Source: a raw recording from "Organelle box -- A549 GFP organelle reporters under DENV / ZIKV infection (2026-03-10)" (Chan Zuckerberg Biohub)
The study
Live A549 human lung adenocarcinoma cells, each well carrying one GFP-tagged organelle marker (NPM1, H2BC21, ACTB, SLC3A2 or G3BP1), were imaged in 3D every 6 h on a spinning-disk confocal, in two uninfected wells, one Dengue virus well and one Zika virus well per marker.

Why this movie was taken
It is one field of uninfected control well A5, one of 29 control fields for this marker, for comparison with infected fields. It was not chosen for its content and may be uneventful. Left panel: GFP-tagged G3BP1, a marker for stress granules, as the archive's maximum projection, which may not span the cells' whole depth; gamma 0.7, fixed contrast, brightest parts may saturate. Right panel: label-free phase of the same field, one plane, reconstructed from brightfield. There are only 4 frames, at 0, 6, 12 and 18 h after the first; for infected wells, filming began a few hours after virus was added. Scale 0.353 µm per pixel. Cells can move, divide or detach unseen between frames. There is no correction for bleaching, drift or focus, and fields of one well may overlap.

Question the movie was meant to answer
Without virus, how is G3BP1 distributed in the cells, and do its distribution, cell shape or cell number change over 18 h?

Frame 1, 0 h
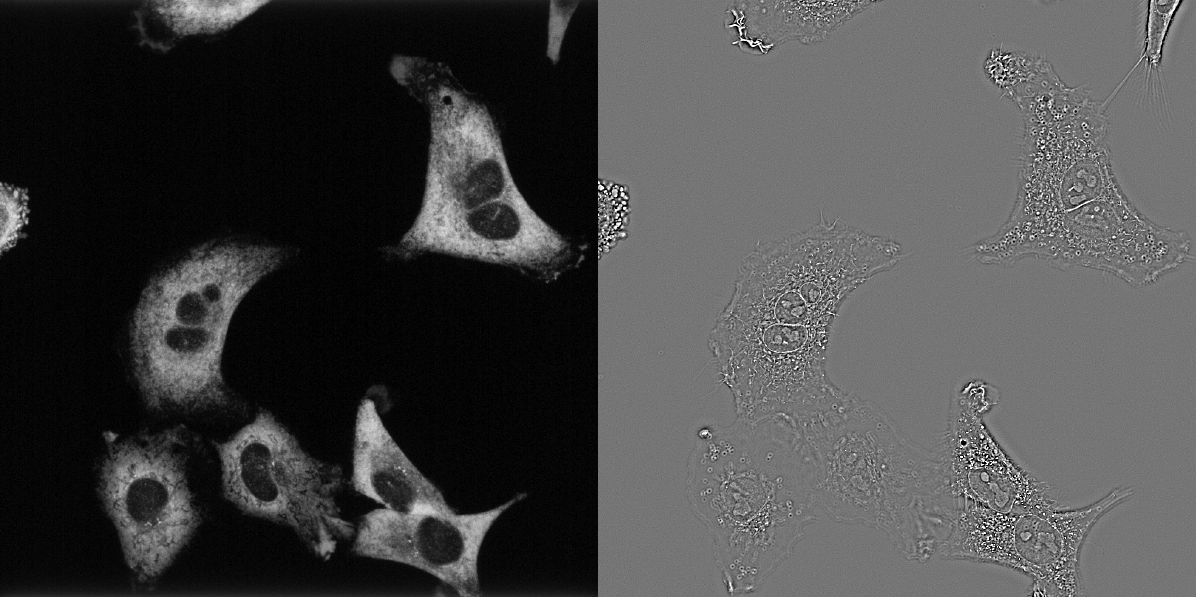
Without virus or other stress, these A549 cells hold G3BP1 in its dispersed state. G3BP1 is an RNA-binding protein, known from other work to condense with untranslated mRNA into stress granules when translation initiation stalls and polysomes release their transcripts; while ribosomes keep mRNA occupied, it stays largely soluble. Flaviviruses can interfere with this response, so this well provides the baseline for the infected ones.

G3BP1-GFP fills the cytoplasm with a fine grain and is largely kept out of the nuclei, which stand out as dark ovals with nucleoli visible in phase. Dark threads and gaps in the flatter cells are probably mitochondria and vesicles displacing cytosol. The signal fades toward cell margins, probably because the cytoplasm thins there. No cell shows the many large cytoplasmic foci of a full stress response. A few tiny bright dots sit beside the nuclei of some lower cells; they could be small G3BP1 assemblies or autofluorescent lysosomes.

The cells are sparse, spread and polarized, with tapering extensions and fine filaments at some edges, consistent with adherent, motile cells. The upper-right cell appears binucleate, and the crescent-shaped cell has two nuclei plus a smaller one, suggesting earlier failed cytokinesis or chromosome missegregation in this cancer line.

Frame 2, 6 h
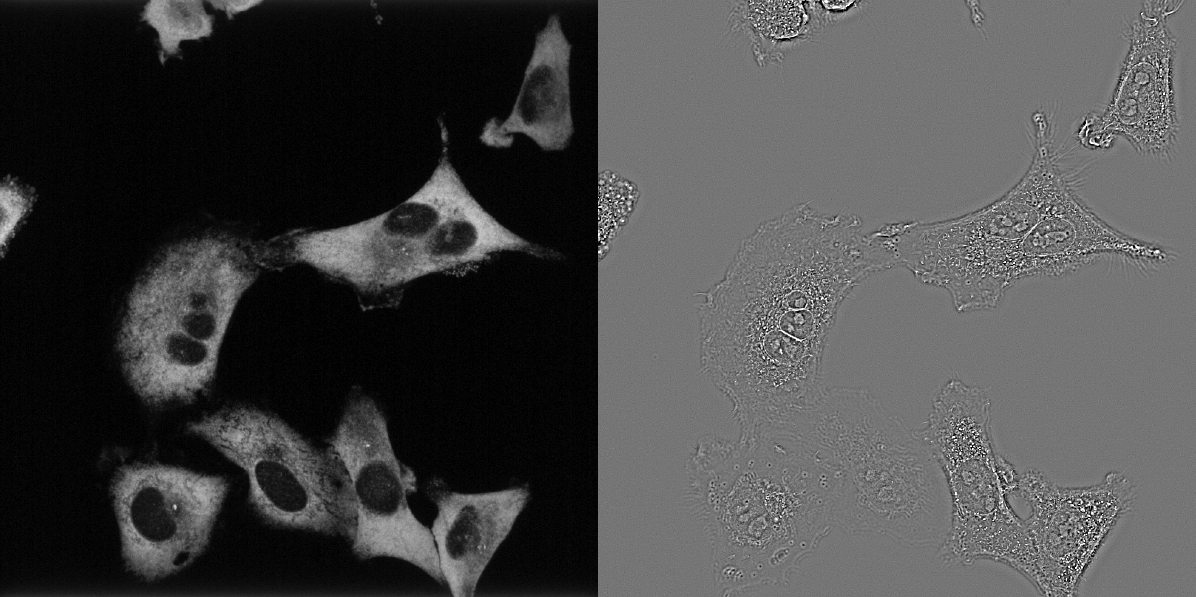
The cells spent these 6 h crawling and reshaping while G3BP1 stayed dispersed, so ordinary motility did not trigger a stress-granule response. The binucleate cell moved its nuclei about 22 µm toward the crescent-shaped cell and now meets it through a thin, G3BP1-poor extension. Its former upper end has narrowed to a slender process, probably still adhering to the substrate. Actin-driven protrusion and rear contraction are the likely causes. The cell whose tip and fine fibres showed at the upper right edge at 0 h has probably crawled fully into view, so it need not be an additional cell. At the upper margin, two compact, thick-edged bodies replace one broad cell; contraction, arrival of a neighbour or a recent division could each explain this, because the field cuts them off. No mitotic figure is visible.

The binucleate cell keeps both nuclei, and the crescent-shaped cell keeps its two plus a smaller one, so multinucleation was stable over this interval.

In the binucleate cell, a few tiny puncta now sit in a dimmer zone beside the nuclei. That zone is probably rich in Golgi and other membranes that displace cytosol, making lysosomal autofluorescence plausible, though small G3BP1 assemblies remain possible. A single brighter focus lies against the nucleus of one flat lower cell. Bright lines within the binucleate cell's nuclei, one already present at 0 h, are probably cytoplasm-filled folds of the nuclear envelope.

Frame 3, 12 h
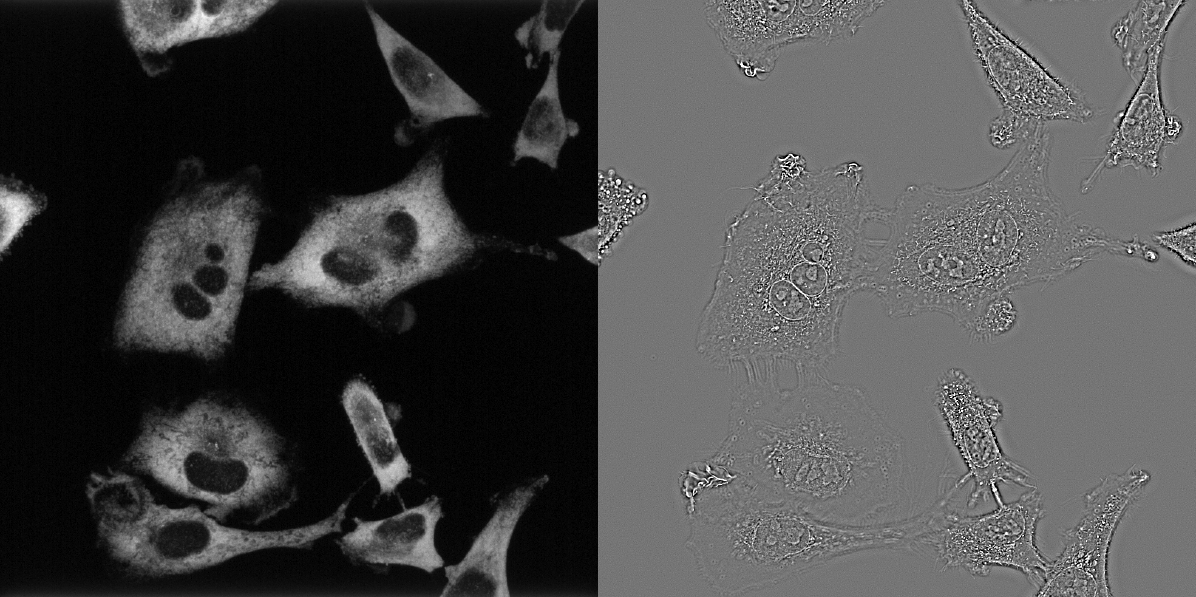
A cell in the lower group has probably just divided while G3BP1 stayed dispersed. Where the broad column-shaped cell stood at 6 h, a narrow rod and a compact cell now face each other, joined by a straight strand about 10 µm long that contains some G3BP1 and swells midway in phase. This resembles an intercellular bridge with its midbody, the last link before abscission, although the mitosis was not seen and a taut retraction fibre could look similar. Finer strands fan out from the rod's base and probably are retraction fibres left as actomyosin drew the cell in. The rod's brighter cytoplasm probably reflects greater thickness, since no large foci formed.

Elsewhere the cells keep remodelling their adhesions. The crescent-shaped cell has straightened, with similar fibres along its lower edge. The binucleate cell has spread, re-extending its slender upper process into a broad sheet, and its nuclei have moved apart, from about 16 to 21 µm between centres.

The most spread lower cell has a kidney-shaped nucleus whose hollow faces a dim zone with tiny puncta. A centrosome and Golgi probably sit there, favouring clustered lysosomes over stress granules. Its neighbour has stretched out a long process toward the rod.

More cells are also in view along the upper and right edges, where they have probably crawled in, though unseen divisions could contribute.

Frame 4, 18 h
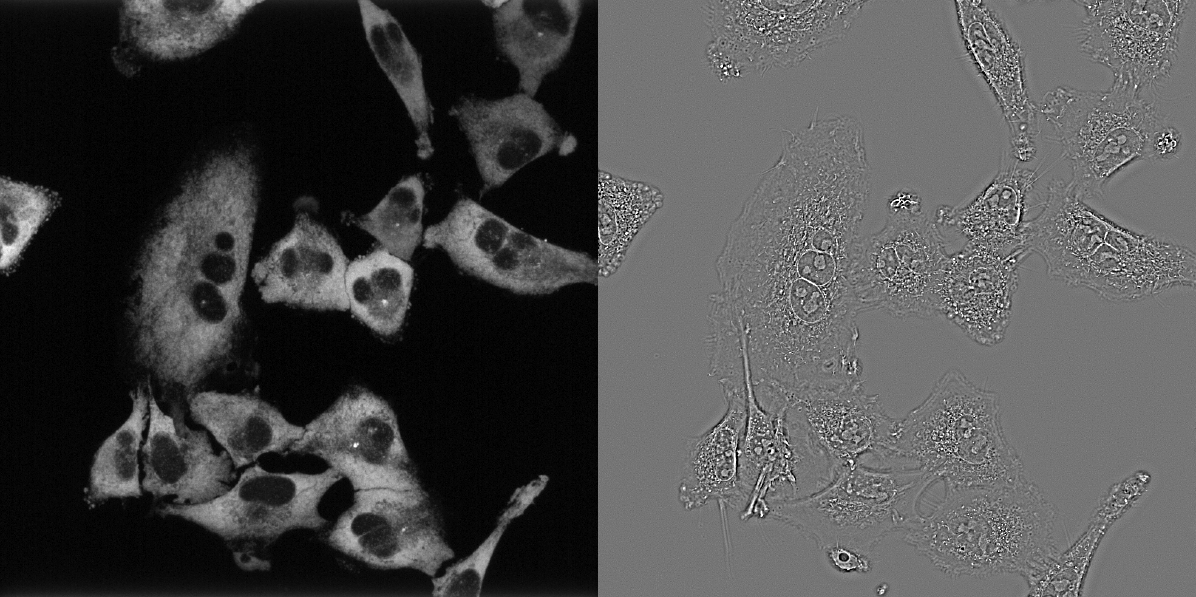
Cell number rose while G3BP1 stayed dispersed, so unperturbed A549 cells probably proliferated here without a broad stress-granule response. Two smaller cells, pressed together along a straight border, now occupy the binucleate cell's place. They are probably its daughters from an unseen mitosis; in other cancer lines, about 90% of binucleate cells entered mitosis (PMC3208627). A third small cell touches them. Its G3BP1 is dimmer, like that of the cells near the upper right, so it is more likely a neighbour, though a third daughter from a tripolar division is not excluded. Each of the pair has paired or lobed nuclei. That would fit abnormal segregation, but about half the cells in view now have lobed or multiple nuclei, as do many cells in other uninfected fields, so it is weak evidence. One cell that has crawled in from the right edge holds three nuclei pressed together. The crescent-shaped cell still keeps its three nuclei as it elongates and spreads.

The lower group has reorganized too. Two cells joined along a fine seam now stand where the rod and compact cell were, and are probably those cells after spreading and settling together. Four smaller cells fill the region of the two widely spread cells. Division plus crawling could produce this, but lineages cannot be traced across 6 h.

Bright juxtanuclear foci stand out in a few cells, notably one of the central pair and one lower cell. Isolated foci like these occur in other uninfected fields from 0 h, so they probably belong to ordinary A549 cells. Their scarcity argues against a full stress response, although lysosomes and small G3BP1 assemblies remain indistinguishable.

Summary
G3BP1 is an RNA-binding protein that, in other work, condenses with untranslated mRNA when translation initiation stalls. In these uninfected cells it stayed dispersed through the cytoplasm and largely outside the nuclei, which is consistent with ongoing translation, although translation was not measured.

At 0 h the cells were sparse, spread and polarized, and two had more than one nucleus. By 6 h the binucleate cell had moved about 22 µm to meet the crescent-shaped cell. At 12 h the binucleate cell had spread, the crescent-shaped cell had straightened, and in the lower group a rod-shaped and a compact cell stood where one broad cell had been, joined by a strand that resembles a midbody bridge. Actin-driven protrusion and contraction probably drove the shape changes.

By 18 h two smaller, abutting cells occupied the binucleate cell's place, with a dimmer third cell beside them, and the lower group had become smaller cells meeting at seams around gaps. The number of cells in view, including those cut by the edge, rose from about 9 to about 17, and the area they cover rose from about 19% to 30% of the field. Division and immigration probably both contributed, but no mitotic figure was caught.

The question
The movie answers this largely for distribution and shape, partly for number. All four frames show diffuse, finely grained cytoplasmic G3BP1, with only scattered puncta and no cell full of large foci. Bright isolated foci numbered zero to three per frame without a steady rise, though the brightest came at 18 h. Two other uninfected fields had a similar density, including equally bright foci at 0 h in one. The same count in one Dengue and one Zika field was several-fold higher, with some cells full of foci, so it would have detected a broad response here. Cell shape changed at every interval, most sharply at 12 and 18 h. Cell number in view rose mainly between 6 and 18 h, but the frames cannot fully separate division from migration. Granules that formed and dissolved between frames would be missed, and brightness differences partly reflect cell thickness. One field cannot represent all controls.

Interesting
1. The crescent-shaped cell kept two nuclei and a smaller one for 18 h. The small nucleus contains a nucleolus-like body and excluded G3BP1 about as well as the others (signal about 7–14% of the surrounding cytoplasm). Their envelopes therefore probably remained a barrier (moderately sure). A nuclear-import reporter, with lamin B1 and cGAS staining, would test for rupture.

2. Two probable divisions went unseen: the rod and compact cell at 12 h, with their bridge-like strand, and the pair replacing the binucleate cell by 18 h. The pair's paired or lobed nuclei might mean abnormal segregation, but such nuclei are common in other uninfected fields (parentage probable, mechanism speculative). Imaging H2B and tubulin every few minutes would show the divisions, spindle poles and midbodies.

3. Bright juxtanuclear foci occur in only a few cells, here and in other uninfected fields. They could be lysosomal autofluorescence, small granules, or G3BP1 on lysosomes, where other work places it when stress granules are absent (PMC8586448; low confidence in any one). LAMP1, TIA1 and poly(A) RNA co-imaging, untagged controls, and cycloheximide, an inhibitor of stress granules (PMC10824102), would separate these.

